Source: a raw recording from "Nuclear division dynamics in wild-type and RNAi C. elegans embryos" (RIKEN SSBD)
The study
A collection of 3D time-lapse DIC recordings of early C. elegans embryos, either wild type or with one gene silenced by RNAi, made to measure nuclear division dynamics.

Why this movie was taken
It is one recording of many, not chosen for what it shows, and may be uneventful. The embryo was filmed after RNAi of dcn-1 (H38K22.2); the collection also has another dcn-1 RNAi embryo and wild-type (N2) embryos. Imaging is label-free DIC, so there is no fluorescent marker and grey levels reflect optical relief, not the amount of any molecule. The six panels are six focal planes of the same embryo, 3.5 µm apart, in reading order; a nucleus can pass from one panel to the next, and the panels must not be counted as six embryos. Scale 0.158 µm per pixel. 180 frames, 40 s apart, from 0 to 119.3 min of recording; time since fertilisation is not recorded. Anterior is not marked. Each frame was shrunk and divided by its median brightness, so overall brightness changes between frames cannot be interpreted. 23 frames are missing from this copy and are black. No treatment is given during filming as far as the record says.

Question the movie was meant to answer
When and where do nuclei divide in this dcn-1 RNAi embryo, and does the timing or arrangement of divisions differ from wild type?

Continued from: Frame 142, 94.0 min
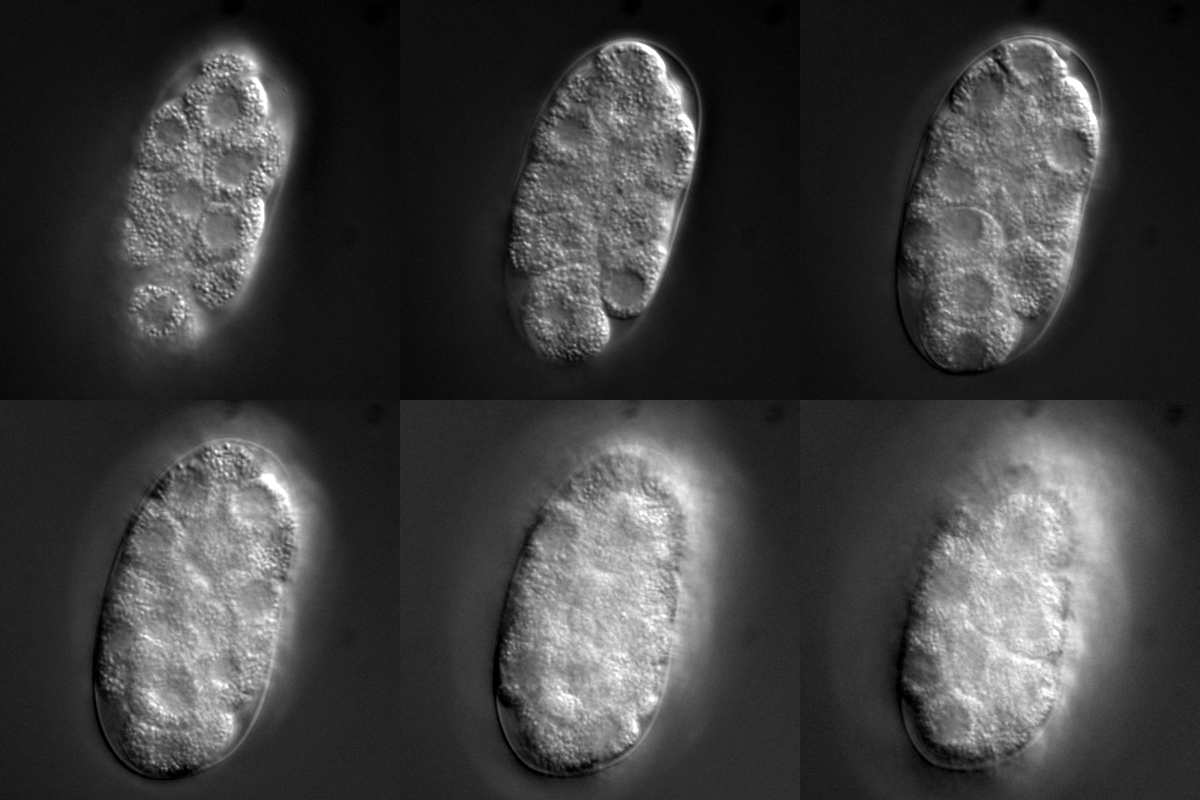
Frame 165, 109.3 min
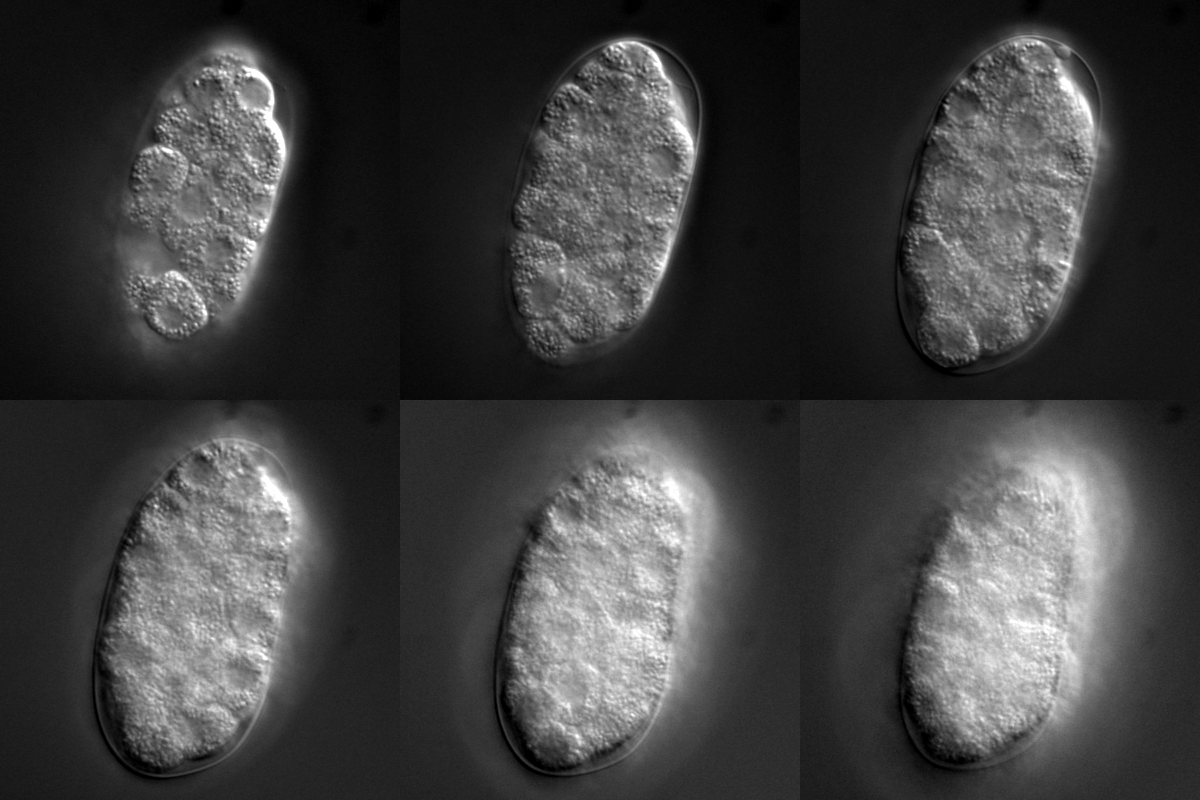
The AB lineage probably completes most of its fifth wave of cleavage, taking the embryo past about 40 cells. Its descendants still have large interphase nuclei at 96.6 min; these blur at 97.3 min, anterior cells round up and furrow from 98.0 min, and nuclei have re-formed in smaller cells by about 102 min. This is roughly 28 min after the previous wave, so the AB cycle is still lengthening, as in wild type.

The lengthwise pair of large nuclei taken as Ea and Ep lies deeper still, remaining visible to about 104 min in the middle planes and no longer distinct by 107 min. Since E's daughters are then about 45 min old, mitosis is plausible; deeper ingression or crowding could also explain it.

A posterior-pole cell, possibly D, probably divides at about 106 min along the depth axis: its nucleus blurs, then two rounded cells appear, one ventral and one deep, with small nuclei that enlarge by 109.3 min. A shift of two existing cells is not excluded. The posterior flank cell, which can be followed from the presumed P4 of earlier, has a round nucleus at 106.6 min that looks lengthened by 109.3 min as neighbours press in. No furrow appears, so squeezing is at least as likely as mitosis. Lineage-dependent timing still appears normal despite dcn-1 RNAi.

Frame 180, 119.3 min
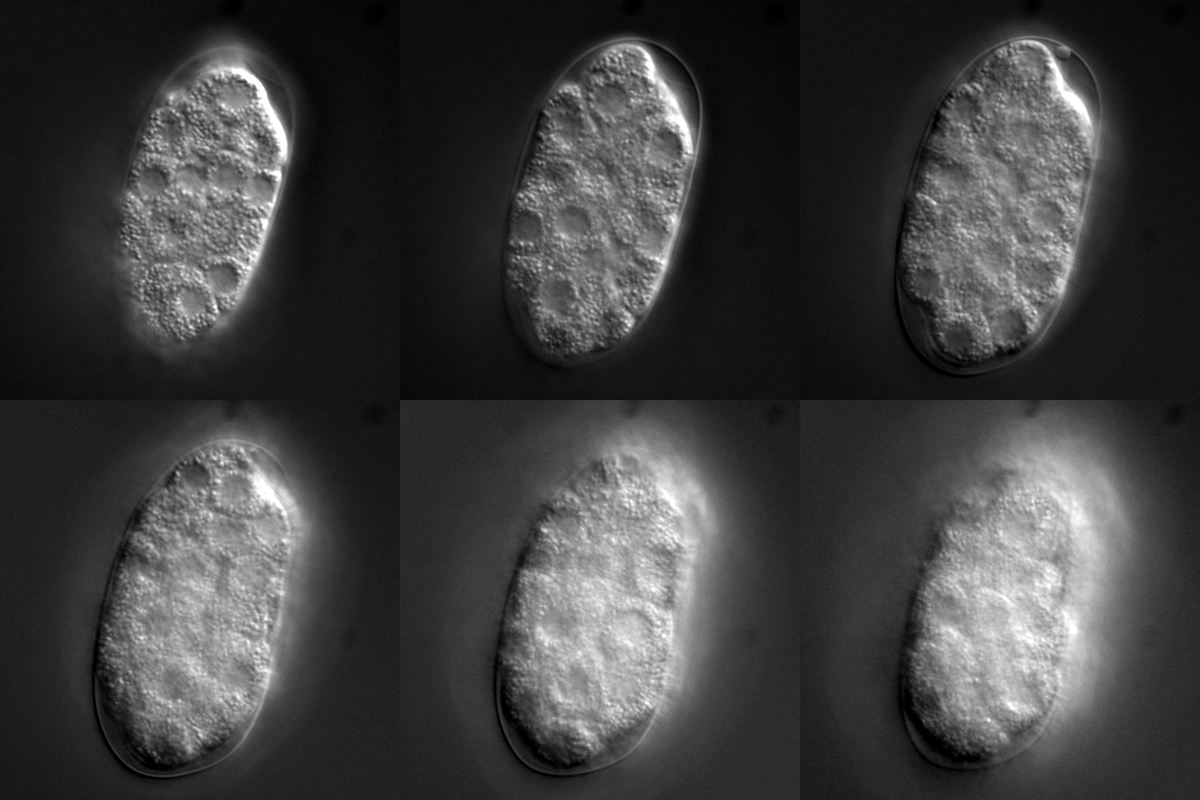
The embryo ends the recording in interphase after most of its latest divisions, with ventral cells packing into a continuous sheet. The ventral flank gap ahead of the presumed P4 narrows by 112.6 min and is closed by 114.6 min as rounded neighbours flatten and spread. Relaxing cortices and cadherin adhesion probably drive this; gastrulation movements may contribute, but ingression is not resolved.

One central ventral cell has a lengthened yolk-poor zone at 110.6 min, probably a late mitosis. By 119.3 min four discrete nuclei form a transverse row there, and enlarged nuclei appear in planes below, so no new synchronous wave has begun.

Two adjoining posterior ventral cells keep their nuclei without furrowing. The flank one, traced as the presumed P4, has a rounded nucleus again by 112.6 min, which favours squeezing over mitosis and fits that lineage's long cycle. The shallower one's nucleus keeps enlarging, as expected after a recent division. Both are undivided, so lack of division alone does not identify P4. A large deep disc may belong to a gut precursor, unproven.

Across the recording, division order, axes and asymmetries look normal after dcn-1 RNAi; knockdown may be weak.

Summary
The early embryo divides a fixed volume inside its eggshell, while polarity sets each cell's size, spindle axis and cycle length. The pronuclei met by 0.7 min and centred, which showed that the embryo was still one cell. The envelopes broke down by about 4 min, and the zygote furrowed at 6.0–6.7 min into a larger AB and a smaller P1. AB cleaved at about 21 min, its spindle tilting as it elongated in the confined shell, and P1 followed near 23.3 min. ABa cleaved at about 35.3 min and ABp at 36–37 min, both across the long axis. EMS then divided lengthwise near 40 min and P2 unequally at 43.3–44 min. Later AB waves fell at about 51–55, 70–72 and 98–101 min. Between them MS divided at 57–58 min, E by 60.6 min, C by 64.6 min, P3 at about 70.6 min and the MS daughters at about 80–81 min. The presumed gut precursors did not divide for more than 40 min, and their nuclei sank inward from about 77 min while the presumed P4 moved ventrally. Many small interphase cells remained at 119.3 min.

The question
The movie answers this partly. Nuclear loss and furrows give the order zygote, AB, P1, ABa/ABp, EMS, P2, then AB granddaughters, MS, E, C and P3. Axes and unequal cleavages resemble published wild type, as the skewed AB division at 21.3 min and the offset AB daughters at 38.0 min show. Later lineages are tentative because deep planes are poorly resolved and frames are missing. Against two N2 embryos of the collection that can be followed as far, timed by the bursts of cleavage movement, the AB cycles are slightly long: about 77 min from AB's cleavage to the fifth wave here, against about 70 min. A third N2 embryo matches this one over its first two AB intervals. A slowing of about 10% in one embryo, with temperature unrecorded, is not proof of a dcn-1 effect. No gross defect is visible. The extent of knockdown is unknown, so normality does not show that DCN-1 is dispensable.

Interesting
1. The AB cycle lengthens, with successive intervals of roughly 14–15, 16, 19 and 28 min. The same trend appears in the two N2 embryos, at about 13, 15, 18 and 24 min, so the lengthening itself is not caused by the RNAi. Falling cell volume or limiting replication and mitotic factors could cause it. Whether the longer last interval reflects DCN-1 loss is open. Histone-GFP lineaging at one temperature in N2, dcn-1 RNAi and chk-1 RNAi embryos, with cell volumes, would test it.

2. AB's daughters shear past each other within about 1.3 min (20.0–21.3 min) as the spindle tilts. The shell may convert spindle elongation into the dorsoventral arrangement. The movement is certain, its mechanical cause inferred. Removing the eggshell or varying compression, with labelled spindles, would test it.

3. ABa's and ABp's daughters become offset at 36.7–38.0 min, which probably reflects chiral cortical flow, known to skew these two divisions (PMC7394549). The offset is clear, but its handedness depends on the image orientation. CUL-3 limits RhoA in mammalian cells, so a dcn-1 effect on flow is a speculative possibility. Imaging myosin-GFP flow in N2 and in embryos with confirmed DCN-1 loss would test it.

